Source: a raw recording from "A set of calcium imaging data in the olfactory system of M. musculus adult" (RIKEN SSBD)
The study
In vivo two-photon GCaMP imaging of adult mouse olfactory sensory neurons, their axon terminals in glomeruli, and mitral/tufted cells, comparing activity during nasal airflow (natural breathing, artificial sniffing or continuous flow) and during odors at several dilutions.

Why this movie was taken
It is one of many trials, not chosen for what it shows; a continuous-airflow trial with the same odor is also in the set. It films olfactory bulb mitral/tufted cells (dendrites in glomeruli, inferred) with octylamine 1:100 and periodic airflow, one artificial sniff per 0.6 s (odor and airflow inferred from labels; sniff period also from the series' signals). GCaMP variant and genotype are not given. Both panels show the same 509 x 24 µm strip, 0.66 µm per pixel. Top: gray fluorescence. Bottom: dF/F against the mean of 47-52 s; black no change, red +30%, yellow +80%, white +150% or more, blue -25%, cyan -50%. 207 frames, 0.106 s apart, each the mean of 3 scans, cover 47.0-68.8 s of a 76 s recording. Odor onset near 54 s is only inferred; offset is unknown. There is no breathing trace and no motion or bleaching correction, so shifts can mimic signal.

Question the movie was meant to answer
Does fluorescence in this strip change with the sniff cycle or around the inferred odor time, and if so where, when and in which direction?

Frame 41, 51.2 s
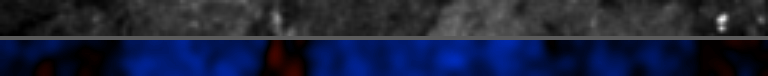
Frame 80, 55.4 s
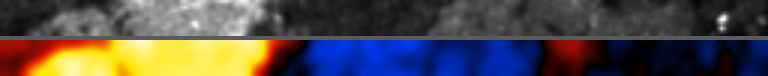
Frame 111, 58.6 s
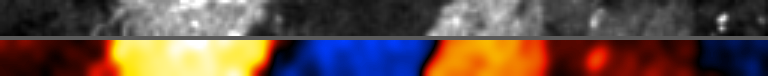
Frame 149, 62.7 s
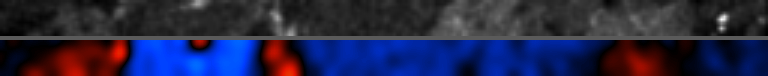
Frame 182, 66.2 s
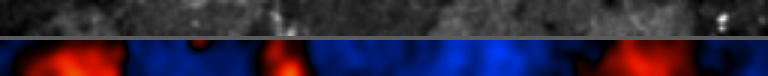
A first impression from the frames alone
The 'offset' patch is already active late in the odor sniffs and grows before its burst. At 55.4 s this patch is raised while the bright glomerulus beside it is below its mean, so it is late in the sniff from the first odor sniff. At 55.0-56.9 s the bright glomerulus has a sharp far border; by 58.7-60.0 s activity continues across it into the patch, and at 60.0-60.7 s the patch outlasts the fading bright glomerulus. The largest rise, about 50% at 61.0 s, falls roughly one sniff after the last odor peak at 60.5 s. A pure offset response is therefore not the only reading: the patch could be a late-phase glomerulus released gradually from inhibition, or one that responds best as residual odor concentration falls. The sampled frames have differing sniff phases, so the build-up needs every frame.

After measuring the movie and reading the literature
Late-sniff glomerulus bursts as odor ends
In two of two pulsed-airflow trials, a small patch of the mouse olfactory bulb responded late in nearly every odor sniff and gave its largest response as the odor seemed to end, without building up steadily beforehand.

No experiment here changes odor duration or concentration, records sensory input, or gives the stimulus time. What follows about cause is therefore inference; odor end is read from the signals.

The patch P is about 30 µm wide along the strip, between a bright glomerulus M and a farther territory F. It is active during odor and late in the sniff. P peaks after M in 9 of 10 odor sniffs in this movie and 10 of 10 in the periodic repeat. Its lag behind M is 0.15 s during odor and 0.08 s in plain airflow; the repeat gives 0.19 and 0.05 s. M and F explain only 12% of P's variation, and frames with P alone active have a maximum inside P. Averaging three scans blurs timing but affects all regions alike.

The claimed growth is not supported as stated. Peaks dip and recover, 21, 29, 29, 16, 15, 15, 26, 33, 35 and 29%, without a trend across the odor in any of four movies, while planted growth was detected in all four. One result goes the other way: sniffs 4-10 of the main movie do rise (rho 0.75, p 0.05, uncorrected). The repeat does not reproduce it. The apparent late spread across the border comes from picking frames at different sniff phases; frame 84 already shows it.

The burst exceeds every in-odor peak in 2 of 2 periodic trials, 54% and 50%. Its half-rise comes earlier in the cycle than all 20 in-odor half-rises, although frame spacing limits precision. At its main-movie peak F is below baseline and M is at +0.02; in the repeat both are slightly below. Continuous airflow gives a smaller event, 12% in one trial, below its in-odor maximum, and 19% in the other, just above it. Pulsed flow may matter, but two trials per condition, probably one animal, cannot establish that.

Two explanations remain close: P prefers weaker odor, or strong odor makes other glomeruli suppress it. Against the second, the large left glomerulus is still active and the suppressed zone still low when the burst starts. An added offset component and late sensory input remain possible.

The nearest opened paper, PMC12236928, shows suppression of cells in later-activated glomeruli. Non-monotonic concentration responses are in PMC11908152, and diverse input timing in PMC8059884. What is left is one glomerulus with both a late response and an earlier, larger burst at odor end. The source paper could not be read, so it may already show this. The reader was right that a pure offset response fails, but gradual release is not the best account.

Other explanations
(1) A distinct offset component added to a late response, 0.15: for - burst exceeds every in-odor peak and starts earlier than all 20 in periodic trials; against - absent as a maximum in 38. (2) Late or residual-odor sensory input alone, 0.10: not testable, no sensory-neuron signal of this glomerulus. (3) Gradual recruitment or release during odor, 0.08: for - main sniffs 4-10 rise (rho 0.75, p 0.05); against - not in 39, 38 or 37, and no full-period trend in 0 of 4. (4) Spill-over, motion or averaging, 0.03: against - low R2, own spatial maximum, small shifts. (5) Pure offset cell, 0.02: contradicted by in-odor responses in 4 of 4 movies. With the best explanation's 0.62 these sum to 1; they are judgements, not fits.

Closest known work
Nearest: PMC12236928 (opened, passages): M/T cells of later-activated glomeruli are suppressed by earlier ones; same early/late logic, but the passages show no burst at odor end. PMC11908152 (opened, passages): nearly half of M/T glomeruli rise then fall with concentration; compatible with a burst at falling concentration, no per-sniff offset result in passages read. PMC8059884 (opened, passages): diverse latencies and facilitating or adapting sniff responses already in glutamate input, little evidence for lateral inhibition; favours the input rival. PMC3578271 (opened, passages): OFF juxtaglomerular neurons proven with three odor durations; different cells. PMC3610170 (opened, passages): apparent M/T offset responses from sniff bursts; here the clock is regular. PMC4672005 (opened): M/T timing depends on concentration and adaptation. PMC5719977 and PMC8578712 (opened): no useful offset passage. Left as new: one glomerulus combining a late in-odor response with an earlier, larger burst at odor end.

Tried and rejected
Growth through the odor: rejected in 4 of 4, with a working planted control; the main-only late rise is kept as contrary evidence. Spill-over: rejected by regression and spatial profile. Motion: small bead shifts, though the bead is 130 px from P and cannot exclude local axial movement. Duplicate frames and saturation: none near-identical, at most 0.4% saturated gray pixels in sampled frames. Averaging: each frame is 3 scans (0.106 s), which blurs timing and could hide substructure, but applies equally to P, M and F and cannot by itself create opposite-sign neighbours; lags near one frame in single sniffs are uncertain. Excerpting to 12 frames per page did create the appearance of growth across the border. Spatial blur of 4 µm is far smaller than the patch. Correction to my first version: trends of sniff means are negative in 3 of 4 movies and of peaks in 2 of 4; 'only with airflow pulses' was too strong.

